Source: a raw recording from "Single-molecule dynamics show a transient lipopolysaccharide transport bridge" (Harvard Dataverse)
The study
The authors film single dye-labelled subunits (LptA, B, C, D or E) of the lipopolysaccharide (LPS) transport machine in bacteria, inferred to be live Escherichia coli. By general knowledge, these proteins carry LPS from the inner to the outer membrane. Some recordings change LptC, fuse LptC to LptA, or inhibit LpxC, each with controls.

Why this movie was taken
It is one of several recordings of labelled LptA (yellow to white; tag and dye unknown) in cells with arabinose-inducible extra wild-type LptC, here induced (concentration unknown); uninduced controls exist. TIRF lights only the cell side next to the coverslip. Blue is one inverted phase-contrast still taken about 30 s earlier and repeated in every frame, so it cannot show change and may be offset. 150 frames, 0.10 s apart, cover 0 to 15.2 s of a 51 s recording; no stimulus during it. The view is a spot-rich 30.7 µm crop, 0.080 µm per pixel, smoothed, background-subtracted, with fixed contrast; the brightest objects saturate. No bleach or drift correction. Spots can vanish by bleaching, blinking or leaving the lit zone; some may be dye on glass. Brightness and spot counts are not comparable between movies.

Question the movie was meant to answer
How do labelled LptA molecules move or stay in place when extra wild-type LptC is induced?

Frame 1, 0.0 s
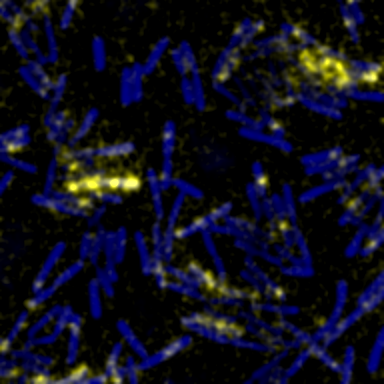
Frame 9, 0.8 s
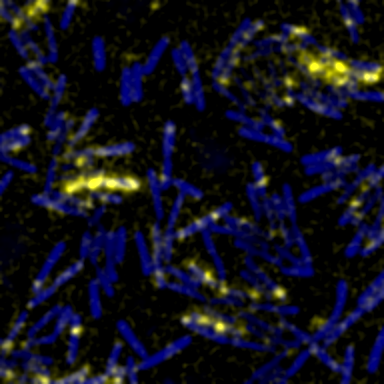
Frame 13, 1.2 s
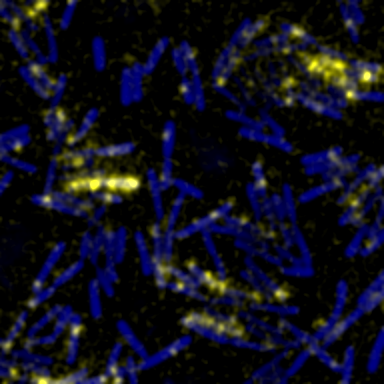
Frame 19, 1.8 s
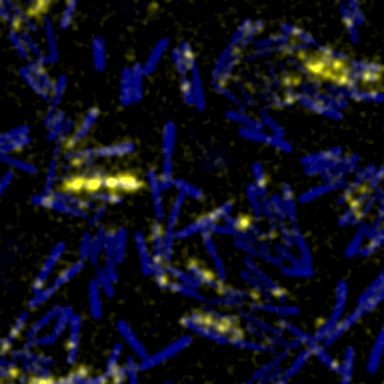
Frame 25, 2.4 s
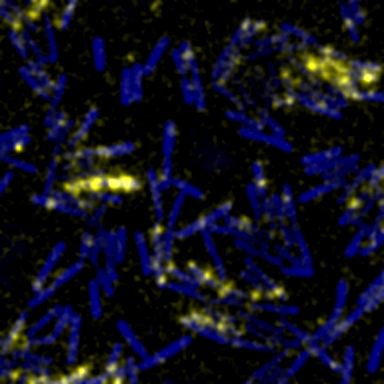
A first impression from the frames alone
The most intense LptA signal lies partly where the phase image shows little dense cell body. Seen: the right part of the brightest structure overlies a clear phase-dense rod, but its left part, including strong foci and a surrounding haze, has little phase-dense material under it. The same mismatch appears in the brightest part of the upper-right mass. The rod above also has a dense right part and a pale left part. Established: cells that lose cytoplasm become phase-pale, and damaged envelopes can take up more dye. Inference: some of the most dynamic-looking foci may belong to ghost, lysing or out-of-focus cells, so their spreading and re-forming may not represent normal Lpt function. If so, the left and right halves of the 'brightest rod' should be analysed as different cells. The phase still is about 30 s older and may be offset, but a uniform offset would not readily remove only half of a rod.

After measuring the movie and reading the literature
Pale cells under bright LptA: probably crowding optics
The brightest labelled LptA does lie partly over cells that look pale, but pale areas are common where cells are crowded and are no more often bright than other areas, so an optical crowding effect is a likelier explanation than dead or leaking cells, although viability was never tested.

The first reader asked whether the strongest LptA signal comes from cells that have lost their contents. If so, its shifting foci would say little about normal lipopolysaccharide transport. The decisive tests, a viability dye and the raw phase image, are not available, so what follows weighs likelihoods.

The mismatch is visible. Along the brightest rod, phase density is 62-81 on the left and 113-130 on the right, while LptA is strong throughout. The upper-right mass lies over phase of about 55. But the left half is not empty: with the yellow removed, a sharply outlined narrow rod lies beneath it along the LptA axis. The channels align to within one pixel.

Paleness goes with neighbours. Phase drops with crowding in six of six movies. Here 73 of 122 points in the most crowded quarter are pale against 8 of 122 in the least crowded, and rods with one freer end are denser at that end in 3 of 3 cases here and 10 of 11 elsewhere. The left half sits in a stack of cells; the right projects into open space. Its phase, 76, is close to the crowding predictions of 76 and 68. Shade-off inside bacterial monolayers is a described phase-contrast effect (PMC9710168).

If pale cells were ghosts with extra dye, they should tend to be bright. In this movie 17 of 145 pale and 32 of 343 other points are in the brightest tenth; in the five other movies pooled, 21 of 344 against 116 of 998. The shift test agrees (44% vs 41%, p = 0.42) but needed 40 planted foci to respond, so a few ghosts could escape it.

Several results go the other way. Crowding explains only about a third of the phase variance, and the better model is partly circular because it uses cell thickness in the same image. The upper-right core is 0.65-1.2 sd paler than predicted, though nearby cells with little LptA are paler still. The left half is as bright as or brighter than the brightest of 78 matched pale points. In one other movie pale points were not commoner in crowds. Some upper-right peaks lie over gaps, which could mean movement, a second layer or damage.

Could processing have made it? Phase optics, background subtraction, the fixed display window and a still taken 30 s earlier could together produce or exaggerate the contrast; the yellow overlay certainly hid the left rod. The 15 s excerpt cannot, as the phase is one still.

Conclusion: a real difference in this image, probably optical for the left half and less certain for the upper right, with no positive evidence for ghost cells.

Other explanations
1. Ghost or lysing cells with extra dye (about 8%). For: unusual brightness of the left half, upper-right core paler than predicted. Against: 128 of 145 pale points here are not bright; the pale half of the rod above is the dimmer half; the equally bright right half is phase-dense. Untested by any viability marker; not excluded for single cells.
2. Out-of-focus, tilted or lifted cell, or a second layer (about 10%; more for the upper right). For: upper-right peaks over gaps, left side spread out in frame 60. Against, for the left half: a sharply outlined ridge, and a perpendicular LptA profile no wider than on the right (about 12 and 13 px at half height, read).
3. Local movement in the ~30 s gap (about 5%). Against: global shift only 1 px. Could explain the left-tip focus and peaks over gaps.
4. Two cells end to end: a separate question, undecided. A phase dip lies at x 93, but a strong focus straddles it and segments 82-90 and 90-98 covary at 0.57; point spread and smoothing also make neighbours covary.

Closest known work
Nearest opened: PMC9710168 (passages), SyMBac: models contrast shade-off near the centre of monolayer colonies and halo with darker cells near the edge. Same: interior cells lose contrast, edge cells stay dense. Differs: no LptA or fluorescence comparison. Left as new: nothing beyond a quality note on this data set.
PMC6372142 (passages): Halo-dye tracking in E. coli; localisations in untagged cells about 5-fold above outside background but over 100-fold below specific signal. Does not test pale cells; the tag here is unknown.
PMC11970677 (passages): varies cell brightness in synthetic colony images; the passages do not address halo.
PMC6988830 and PMC5364506 (not opened, openings only): phase-contrast halo, the first also shade-off.
PMC3774629 (not opened, opening only): non-specific dye binding in single-molecule tracking.
PMC10842706 (source): could not be opened.

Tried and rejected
Global misregistration: rejected, 1 px. Overlay colour as sole cause: rejected, the phase difference exists in blue alone, though the yellow hid the left rod. Different fading left and right: not found (0.80, 0.77). Slightly longer persistence on the left (autocorrelation 0.47 vs 0.38 at 0.5 s) not pursued: saturation (3% left, 19% middle, 12% right) biases it and there is no replicate. General enrichment of LptA on pale cells: not found in 6 movies, power limited. In 2 of 5 other movies LptA rises with phase after crowding (0.38 each), opposite to the ghost idea; not pursued.

